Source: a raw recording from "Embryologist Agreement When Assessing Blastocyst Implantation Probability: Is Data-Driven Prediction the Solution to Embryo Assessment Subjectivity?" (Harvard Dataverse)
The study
The authors examine how embryologists assess human IVF embryos from time-lapse videos, and compare this with data-driven prediction. The deposit's spreadsheets show that embryologists and a model graded the videos for implantation probability and that three embryologists gave Gardner scores. The grade and outcome of this embryo are not given in the caption.

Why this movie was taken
It is one recording of many, collected for that grading and not chosen for any event. It shows one living human embryo in a round culture microwell of a time-lapse incubator (EmbryoScope-type, inferred). Grey is label-free transmitted light at one focal plane; there is no fluorescent marker. The large ring is the well wall. There are 474 frames about 15 min apart, from 0.8 h to 119.1 h on the instrument's clock (zero inferred to be insemination); frame 100 = 25.5 h, 200 = 50.6 h, 300 = 75.6 h, 400 = 100.6 h. No treatment is recorded; insemination method, culture conditions and pixel size are unknown. The 687 source frames were resampled to even steps; a later part with no embryo in view was cut. The compressed video was shrunk, corner labels blanked, and not registered. Abrupt whole-field changes of position, focus or brightness are probably instrument or dish handling.

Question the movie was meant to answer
How does this embryo change over the recording, and when, as a basis for grading it?

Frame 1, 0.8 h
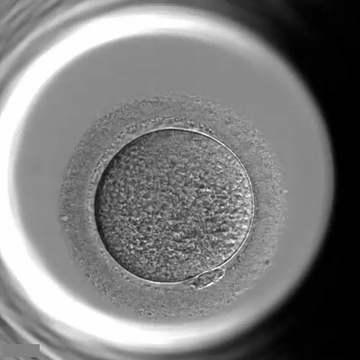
The system is a single human egg at the start of development, enclosed by its zona pellucida, the glycoprotein coat that binds sperm and later holds the blastomeres together. The egg lies close against the coat with little perivitelline space, and a flattened, grainy polar body is tucked between them. That body is probably the first, shed when the egg reached metaphase II. No surrounding cumulus cells remain, so the egg was stripped before loading; this early on the clock, that favours ICSI, though the method isn't recorded.

In human eggs generally, sperm-triggered calcium oscillations release the metaphase II arrest. The egg then expels a second polar body, forms two pronuclei, and cleaves on stored maternal RNA and protein until the embryonic genome takes over, mainly around the 4–8-cell stage. Compaction and a fluid-filled blastocyst normally follow by about day 5. The recording tests whether this embryo meets those steps, and when, as the basis for grading it.

At 0.8 h the cell is round and undivided, with evenly granular cytoplasm rich in organelles. No pronucleus and no clear second polar body is visible, which fits an egg just inseminated, but this frame alone cannot show that fertilization has succeeded.

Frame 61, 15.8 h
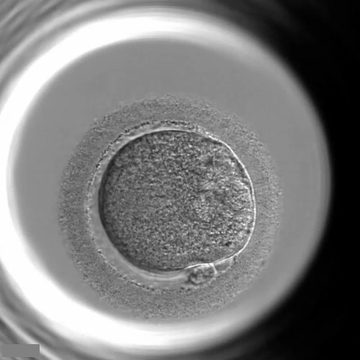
The egg has most likely activated and finished meiosis II. A second, smoother body appears beside the original polar body between 3.3 and 5.8 h and persists, the place and time expected for the second polar body. Fragmentation of the first is less likely, since the first stays whole next to it. This supports the earlier reading of which body came first.

The cell then draws away from the zona on one side, so a perivitelline space is clearly open by 15.8 h. Activated eggs typically contract and lose some volume, and cortical granule release modifies the coat; none of that chemistry is visible here. Coarse granules gather centrally by 5.8 h, leaving a smoother rim, probably organelles being moved along sperm-aster microtubules.

From 13.3 h the cytoplasm becomes uneven on one side, where the cell surface also flattens and bulges. Faint paler patches there may be pronuclei slightly out of focus, but I cannot count two, so normal fertilization remains unproven. The cell has not divided.

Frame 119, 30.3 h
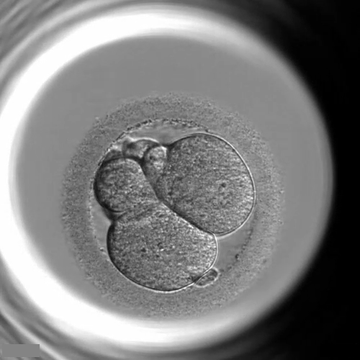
The zygote completes its first mitosis and cleaves into two cells, then one daughter throws out a large lobe. From 18.3 h the pale patches noted earlier clear of granules and resolve into two rounded, touching areas. Each holds dark nucleolus-like bodies, some lined up near the shared border by 24 h. They are most likely two pronuclei, the normal count, though one is never in sharp focus. Both are present at 25.6 h and gone by 25.8 h, which fits nuclear envelope breakdown. A grainy round body appears beside them at 25.1 h and outlasts them by about an hour, so it is more likely a vacuole or organelle cluster than another pronucleus.

The cell is slightly elongated at 27.8 h, and by 28.1 h a furrow has split it into two similar cells. That is about 2.3 h after the pronuclei fade, close to the 2.4 h average of transferred blastocysts in another clinic (PMC4074839). Fragments bud off at one end of the furrow from 28.3 h. From 29.3 h the lower cell bulges at the same place, and by 30.3 h the bulge is a rounded lobe that could pass for a third cell. Its border with the parent is only partial and no nucleus is clear in it. Because it grows from one cell an hour after the furrow closed, unstable cortex explains it better than a direct cleavage into three.

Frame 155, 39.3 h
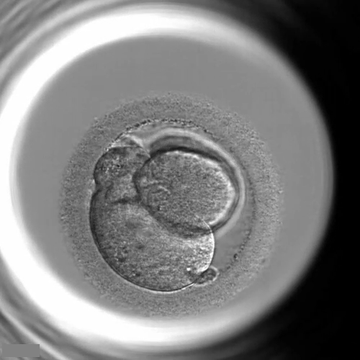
The embryo stays at two cells for about 11 h, then its upper blastomere divides. By 31.8 h the lobe of the lower cell has been drawn smoothly back into its parent, so it was probably unstable cortex still settling after cytokinesis. Refusion of a separate cell (reverse cleavage) is less likely, since no complete border ever formed, but it is not excluded. The fragments gather into a cluster beside both cells.

Both blastomeres rebuild interphase nuclei. The upper one is visible from 31.8 h as a faint round area with several nucleolus-like bodies, with a fainter one in the lower cell. They become hard to see by about 37.6 h, fitting mitotic entry or loss of focus. Between 38.8 and 39.1 h a sharp, smaller cell replaces the upper blastomere's broad outline, set against a blurred larger arc. These are probably its two daughters, stacked along the optical axis. At 39.3 h the other blastomere has only a short crease beside the fragments and is still one cell. The two-cell stage is close to the usual length, about 10.4 h on average in transferred blastocysts (PMC4074839).

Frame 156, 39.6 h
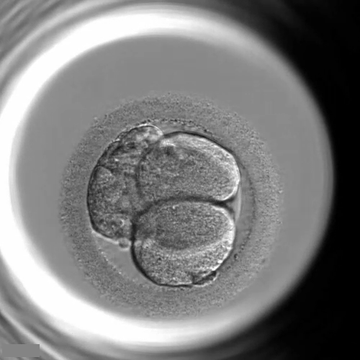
The second blastomere now appears to be dividing as well, about half an hour after its sister, so the two cells are nearly synchronous. Within about 15 minutes a deep cleft cuts into its former broad outline. A rounded cell is left on one side, a grainy mass mixed with fragments on the other, and perivitelline space opens between them. That speed fits an actomyosin ring closing. Rolling of the cells could contribute, but the small body at the far edge of the lower cell stays in place, which argues against the whole embryo turning.

The sister's two daughters are probably still stacked in depth. A darker oval within the lower cell and a matching darker area in the upper one suggest a single cell lying behind both, and a blurred arc still shows in the cleft beside them, where that cell's edge would be. Four cells are therefore likely, but overlap prevents an exact count. Whether the grainy mass is a nucleated daughter or mostly fragments is also unresolved, since no nucleus is clear.

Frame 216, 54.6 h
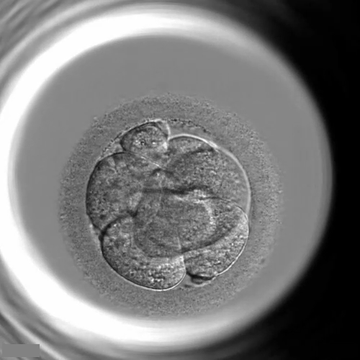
The embryo spends about 12.5 h in interphase at roughly the four-cell stage, then enters its third round of cleavage. The grainy mass beside the large cells is now better read as a nucleated blastomere with fragments around it: from 42.1 to 52.1 h it contains a round, nucleus-like area with nucleolus-like dots. The steady oval overlap in the lower cell supports a fourth cell at another depth.

Between 52.1 and 52.3 h the lower blastomere divides. Within about 15 minutes a cleft splits its outer margin into two rounded cells, while the small body at that edge stays nearly in place, arguing against simple rotation. At 54.1 h, just as fast, the upper cell's outline gives way to a body drawn toward the fragments and a sharp oval cell, with space opening between them. This is probably a second division, though a shift of the deep cell could contribute. By 54.6 h the upper cells have spread along the zona again. About six cells are likely, though overlap prevents a firm count.

This timing is near usual for human embryos. The embryonic genome should be taking over around now, but activation isn't visible. The small rounded body beside the upper cell could be a fragment or a small blastomere.

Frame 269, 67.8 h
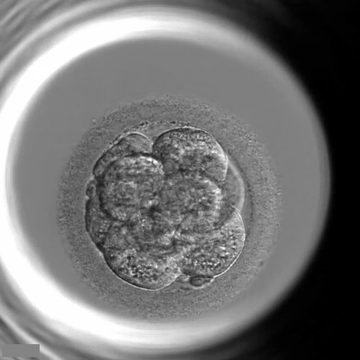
The embryo completes most of its third cleavage round, then settles into a slower interphase at roughly eight cells. The blastomere on the side where the earlier fragments clustered is smooth at 54.6 h but ruffled and lobed by 56.8 h. By 59–61 h a large rounded cell and several smaller bodies occupy its place, probably daughter cells plus fragments pinched off by unstable cortex during division. At 56.8 h a crease also cuts into the oval seen through the lower cells, so the deep fourth blastomere is probably dividing too.

The lower pair and upper cell keep their places from 56.8 h, supporting true division in the last note. The small upper body is lost from view around 61–63 h, and a flatter, smooth cell appears nearby by 65.6 h; whether they are the same is unclear.

At 67.8 h most outlines remain convex and separate, so compaction, which needs E-cadherin adhesion and cortical tension, has not clearly begun. The blurring of inner borders could be early adhesion, overlap or focus.

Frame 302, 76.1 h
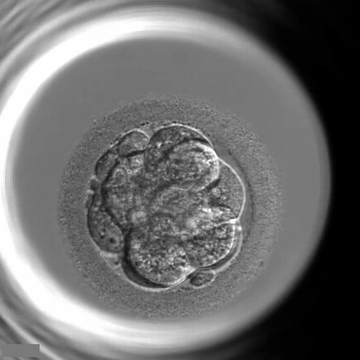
The embryo leaves its roughly eight-cell interphase and begins the fourth cleavage round, with blastomeres dividing out of step. Little changes until 70.6 h. By 71.8 h a second curved outline lies inside the lower blastomere's margin, and by 73.3 h two overlapping cells are clear there, probably its daughters. At 73.3 h its neighbour is sharply round, and the smooth cell along the zona has drawn up into a small, grainy bulge, both fitting mitotic rounding by cortical actomyosin. By 74.8 h a double contour edges the neighbour, while the bulge flattens again and by 76.1 h spreads along the coat. The upper blastomere then also shows two stacked outlines.

The small peripheral body ends near its starting place, arguing against whole-embryo rotation, though cells shifting in depth could create some contours. Roughly 10–14 cells are plausible, but overlap prevents a count and the smooth cell's division is unproven. Deep clefts and convex margins show that compaction is still not established; dividing cells typically loosen their contacts temporarily.

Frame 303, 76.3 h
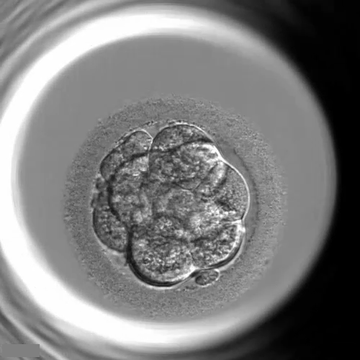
The embryo shows no clear new developmental step in these 15 minutes. The well and embryo shift and the focus changes, probably through dish handling, so we are seeing a slightly different optical slice of much the same cells. The main peripheral blastomeres, the small body beside the lower pair and the fragments along the zona keep their relative places, which argues against the embryo rolling within its coat.

The double contours at the margin of the lower cells now look like one thick dark border. In the lower blastomere this continues a narrowing already under way over the past hour, probably as one daughter slides under the other. Its second outline arose within 15 minutes at 71.8 h, with the small body unmoved, so a division remains the best reading there. The neighbour's double contour, the two upper peripheral bodies that now look like one elongated cell, and the upper blastomere's less distinct stacked outline are weaker evidence, since a change of depth alters them. The 10–14 estimate therefore stays loose. Clefts between convex outer cells persist, so compaction is still not established.

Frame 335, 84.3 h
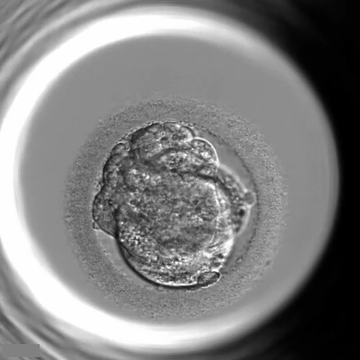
[84.3 h] The embryo compacts: separate blastomeres pull together into a morula, though not all of them join. The cleft between the lower pair fades by 77.6 h and is gone by 79.1 h. The outer margin then straightens, and by 81.6 h most cells form one smooth, rounded mass with few visible borders. E-cadherin adhesion and actomyosin tension at the outer surfaces probably drive this, flattening cells together. The mass shrinks from the zona, opening perivitelline space, while the small peripheral body stays in place, so rotation is not the cause.

Several bodies remain outside at the top and along the fragment-rich side. Their size suggests some are whole blastomeres, making compaction partial; others may be fragments. Exclusion of abnormal cells is known in human embryos, but chromosome content isn't visible here.

From 83.1 h a thin crescent lies beside the mass opposite the fragments, and by 84.3 h it is grainy and carries a small round body. A flattening outer cell or renewed loosening seems likelier than an early cavity, since no clear fluid space is visible.

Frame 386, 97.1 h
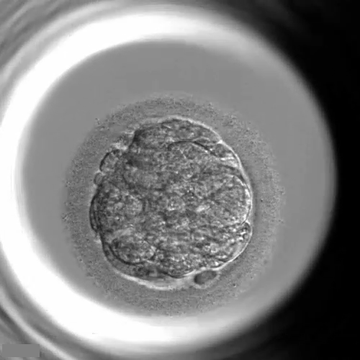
The first compaction does not hold: the morula loosens for several hours, then compacts again. The crescent noted at 84.3 h fills out into a grainy outer lobe by 86.3 h, supporting loosening over cavitation. By 88.6 h the outer cells bulge with deep clefts between them, and one forms a smooth, clear dome. Renewed divisions probably contribute, since cells in mitosis round up and weaken contacts. But the dome persists at 90.8 h, longer than one mitosis usually lasts, so blebbing or uneven cortical tension is also possible.

From 92.8 to 94.8 h the dome and lower lobes are drawn into a nearly smooth outline, fitting restored adhesion and actomyosin tension. By 97.1 h the mass nearly fills the zona and inner cell contours reappear, partly through a focus change. Its smooth rim may be outer cells flattening toward trophectoderm, but no definite cavity is visible and the zona has not clearly thinned. Small bodies remain outside along the fragment-rich side, so exclusion persists, though less than at 84.3 h.

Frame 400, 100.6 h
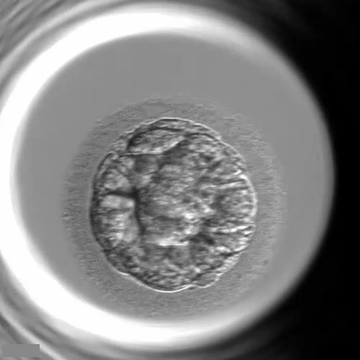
The embryo starts to cavitate, passing from morula to early blastocyst. On the fragment-rich side, a cleft between outer cells and the central mass appears by 98.3 h. It widens into a smooth, granule-free pocket by 99.3 h, and by 100.1 h a second clear area lies under the mass. In mammalian embryos generally, outer cells seal with tight junctions and pump sodium inward, drawing in water that pries open weak contacts. Several pockets that later merge would fit this, though merging isn't seen. A vacuole is less likely, since the first pocket is bordered by several cells, and a focus shift alone would not explain its steady growth.

Opposite the pocket, fine radial borders divide the outer cells, supporting an outer epithelium forming. The central mass may include future inner cells, but their fate isn't visible. The embryo barely enlarges and the zona isn't clearly thinner, so expansion hasn't begun. An elongated upper cell remains partly set apart, so its incorporation is uncertain. Motion blur at 100.6 h hides fine borders.

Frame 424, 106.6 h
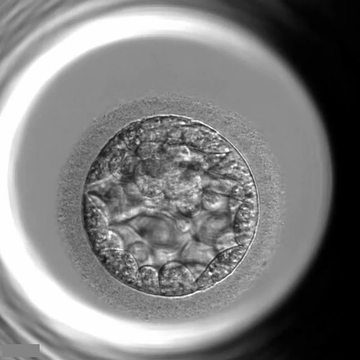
The embryo becomes a blastocyst: its separate pockets join into a cavity, it briefly deflates in part, then it refills and starts to expand. Clear spaces on the fragment-rich side and beneath the central mass spread by 101.6–102.6 h and are continuous in this plane by 103.6 h, supplying the merging missing from the last note. Continued sodium-driven water entry behind tight junctions probably powers this.

Between 103.6 and 103.8 h the wall beneath the central mass pulls inward by about a sixth of the embryo's radius. A gap opens between it and the zona, and the cavity there nearly vanishes as neighbouring cells bulge in. Loss of fluid through junctions not yet fully sealed is the likeliest cause, perhaps helped by cell contraction; a focus shift would not open such a gap. The wall is back against the zona by about 105.1 h and the cavity broad again by 105.6 h, so the leak seals. Much of the outline elsewhere holds, so this is a partial contraction, unlike the loss of over half the volume that clinics call a collapse (PMC6993169).

By 106.6 h the embryo is slightly larger and its margin lies smoothly against the zona, as expected from fluid pressure; any zona thinning is slight. Granular wall cells still dome into the cavity, so this probable trophectoderm has not flattened. The cell cluster opposite the main cavity may be the inner cell mass, but its boundary is unclear.

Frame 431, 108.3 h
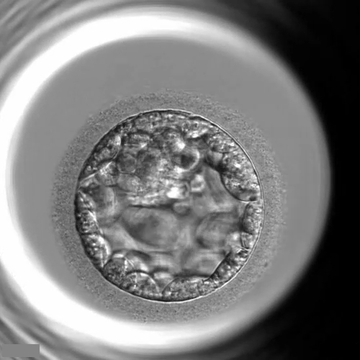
The blastocyst is now clearly expanding. It widens by about 6% in 1.7 h, with no collapse along the way, so if it is near-spherical its volume has risen by roughly a fifth. The zona thins slightly but fairly evenly around it, which fits fluid pressure stretching the coat and a wall sealed well enough to hold it.

From 107.3 h the cavity extends up between the central mass and the neighbouring wall, and by 107.8 h a clear space separates them. The mass stays attached on the other side, making it a stronger candidate for the inner cell mass, though its cells still look loosely packed and some may lie at other depths. Two small round bodies at its cavity-facing edge persist for several frames; they are probably fragments or small cells left behind as contacts part.

Wall cells opposite the mass change from tall domes to broader, lower profiles, so probable trophectoderm has begun stretching there. Cells beside the new space still bulge inward, so flattening is uneven.

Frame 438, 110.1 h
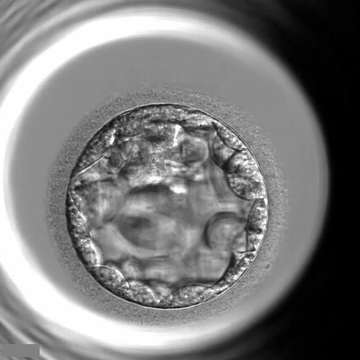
The blastocyst keeps expanding, steadily and without collapse. Its mean diameter grows by about 7% in 1.8 h, so its volume probably rises by 20–25% if growth is similar in depth. The zona thins a little further and the outline becomes more nearly circular, as expected when a sealed epithelium holds rising fluid pressure.

The candidate inner cell mass draws back toward the wall it is attached to. Its cavity-facing edge stays nearly level until about 109.8 h, then is clearly higher by 110.1 h, and the two small bodies there lose their separate outlines. Closer packing or spreading along the wall could explain this, but a focus shift may add to the last step. Rounded cells on its flank change outline between frames, so it isn't yet tightly packed.

Probable trophectoderm cells on both sides become lower, with straighter inner borders, fitting stretch. Flattening is still uneven: cells beside the mass bulge inward, and a round profile in the cavity, sharper from 109.3 h, is probably a wall cell at another depth.

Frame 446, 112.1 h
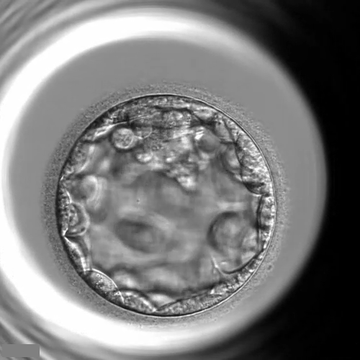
The blastocyst keeps expanding without collapse: its diameter grows by about 8% in 2 h, implying roughly 25% more volume if growth is similar in depth. The zona is now visibly thinner, as expected of a coat stretched by fluid held behind a sealed epithelium.

The cavity opens along the fragment-rich flank of the candidate inner cell mass by 111.3 h, so clear fluid now borders the mass on both sides and its attachment narrows toward the upper wall. The mass isn't packing tightly, which weakens that option in the last note. A ragged lobe hangs into the cavity, and a round, grainy body stands out at its flank by 111.8 h, possibly a loosely attached cell or a fragment.

Probable trophectoderm opposite this flank flattens further. On the fragment-rich side, however, two rounded profiles replace a broad, low one between 111.8 and 112.1 h. That speed fits mitotic rounding or a recent division, though no chromosomes or cleavage furrow are visible and blebbing remains possible.

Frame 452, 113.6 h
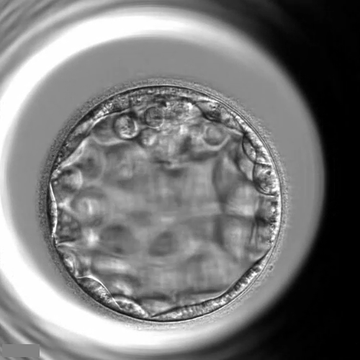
The blastocyst keeps expanding without collapse: its diameter grows by about 6% in 1.5 h, implying nearly 20% more volume if growth is similar in depth. The zona thins further, as expected from sustained fluid pressure behind a sealed wall.

A probable trophectoderm cell on the wall above or below the cavity appears to divide. Its single oval profile holds until 113.1 h, then two smaller ovals separated by a pale gap occupy its place at 113.3 h and persist to 113.6 h. The speed fits cytokinesis in the plane of the wall, which would add cells as it stretches. No chromosomes are visible, so focus could still contribute.

The candidate inner cell mass loses its hanging lobe, and its cavity-facing edge becomes flatter and higher by 113.3 h, probably through retraction or spreading along the growing wall. The grainy round body stays at its flank, so it is attached. Distinct rounded cells within the mass show it is still not tightly packed.

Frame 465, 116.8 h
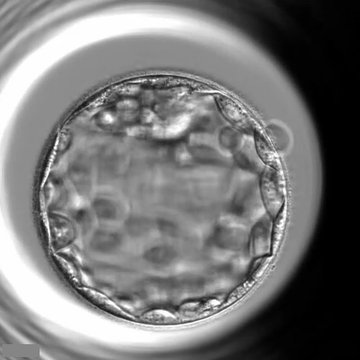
The blastocyst keeps expanding without collapse, but more slowly: its diameter grows by about 6% in 3.2 h, roughly half the recent pace. The zona thins further. Rising resistance from the stretched coat, or small leaks, could slow net filling.

A smooth, pale sphere appears outside the zona at 115.1 h, faint at first and fully rounded by 115.8 h, then stays fixed to the embryo's flank. It is probably a cytoplasmic bleb or trophectoderm process squeezed through a narrow opening, a possible early step toward hatching. An ICSI puncture could provide that opening, but no gap or stalk is visible, and an extruded fragment or stuck debris remains possible.

The candidate inner cell mass withdraws from the flank nearest this sphere. A round cell-like body there is left near the wall, separated by clear fluid from 115.8 h. The mass is narrower and its cell borders blur, fitting tighter packing, though focus contributes. Many neighbouring wall cells become elongated, lens-shaped trophectoderm profiles, but some cells opposite still bulge inward.

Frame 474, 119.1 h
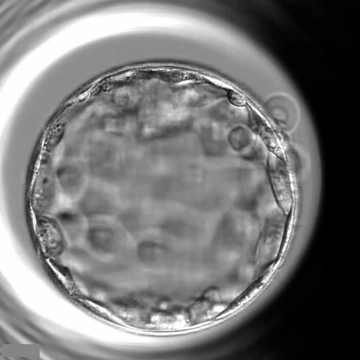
The blastocyst keeps expanding without collapse and probably begins pushing material through its coat. Its diameter grows by about 7% in 2.3 h, implying over 20% more volume if growth is similar in depth, so the slowing in the last note doesn't continue. The zona thins further.

A second sphere emerges beside the first at 117.3 h and enlarges to become the bigger one, with a round inclusion, by 119.1 h. Repeated outgrowth at one site makes stuck debris unlikely and favours pressure-driven blebs or trophectoderm processes. Beneath them, a lens-shaped wall cell shrinks to a small, rounded profile between 117.6 and 117.8 h, and its neighbour becomes irregular. Cytoplasm leaving through a gap could link these changes, but no opening is visible and retraction or stretch could explain them. Hatching isn't established.

The candidate inner cell mass stays attached, blurred partly by focus, with the round body still separate. Across the cavity, wall cells seen face-on show polygonal borders around probable nuclei, supporting a continuous trophectoderm; some still bulge inward.

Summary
A fertilized human egg divides on maternal supplies without growing, then its cells adhere, form a sealed pumping epithelium and inflate a cavity. Here a probable second polar body appears by 4.1 h. Two probable pronuclei lie together from about 18 h and are gone by 25.8 h. The first cleavage gives two cells by 28.1 h, with fragments and a transient lobe on one of them. They divide at 39.1–39.6 h to about four cells, followed by about six by 54.6 h and eight by 67.8 h, all limited by overlap. A further round begins at 71.8 h. The cells compact at 77–82 h, loosen by 88.6 h and recompact by 94.8 h. Fluid pockets open from 98.3 h and join by 103.6 h. The young cavity partly deflates at 103.8 h and is broad again by 105.6 h. From 106.6 to 119.1 h the blastocyst expands without collapse as its zona thins. Probable trophectoderm flattens unevenly, while a loosely packed candidate inner cell mass stays attached. By 119.1 h the blastocyst has more than four times the original egg volume, assuming spherical shape. Tight-junction sealing and sodium pumping, known from other work, probably drive this.

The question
The movie answers it partly. The sequence and timing are clear: undivided at 0.8 h, multicellular at 54.6 h, partly compacted at 84.3 h, expanding at 110.1 h and fully expanded with a thin zona at 119.1 h. If clock zero is insemination, first cleavage (28.1 h), first cavity (98.3 h) and blastocyst (103.6 h) lie near the averages of transferred blastocysts elsewhere, about 27, 100 and 105 h (PMC4074839). Expansion would fit about Gardner 4; hatching (5) is not established because no opening is visible. The inner cell mass is small or blurred and the trophectoderm continuous but uneven, so one focal plane does not support firm letter grades. A normal pair of pronuclei is likely but not proven, and exact cell counts remain uncertain. Early fragmentation and unstable compaction count against the embryo, an ordinary timetable and steady late expansion for it. Chromosome content and implantation cannot be read from these frames.

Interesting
1. About an hour after the first furrow closes, a lobe grows from one daughter (29.3–30.3 h) and merges back by 31.8 h. It could be unstable cortex after cytokinesis, or reverse cleavage of a briefly separated cell. I favour the first, because its border stays partial. Membrane and chromatin imaging in donated zygotes would separate them.

2. Compaction fails and recovers between 84 and 95 h, with bodies left outside. Mitotic rounding may loosen contacts, or weak adhesion may sort out abnormal cells; excluded cells in other human blastocysts often lack chromosomes (PMC5575028). The loosening is fairly certain, its cause is not. Live E-cadherin, myosin and chromatin imaging, plus sequencing of excluded cells, would test it.

3. Two spheres emerge outside the zona at one site (115.1 and 117.3 h), while nearby wall cells change shape. They may be trophectoderm blebs or processes passing through a puncture or local weak spot. An embryo origin is likely, the route uncertain. Membrane labelling with optical sectioning could show a connecting stalk; comparing ICSI with conventional insemination would test the puncture idea.

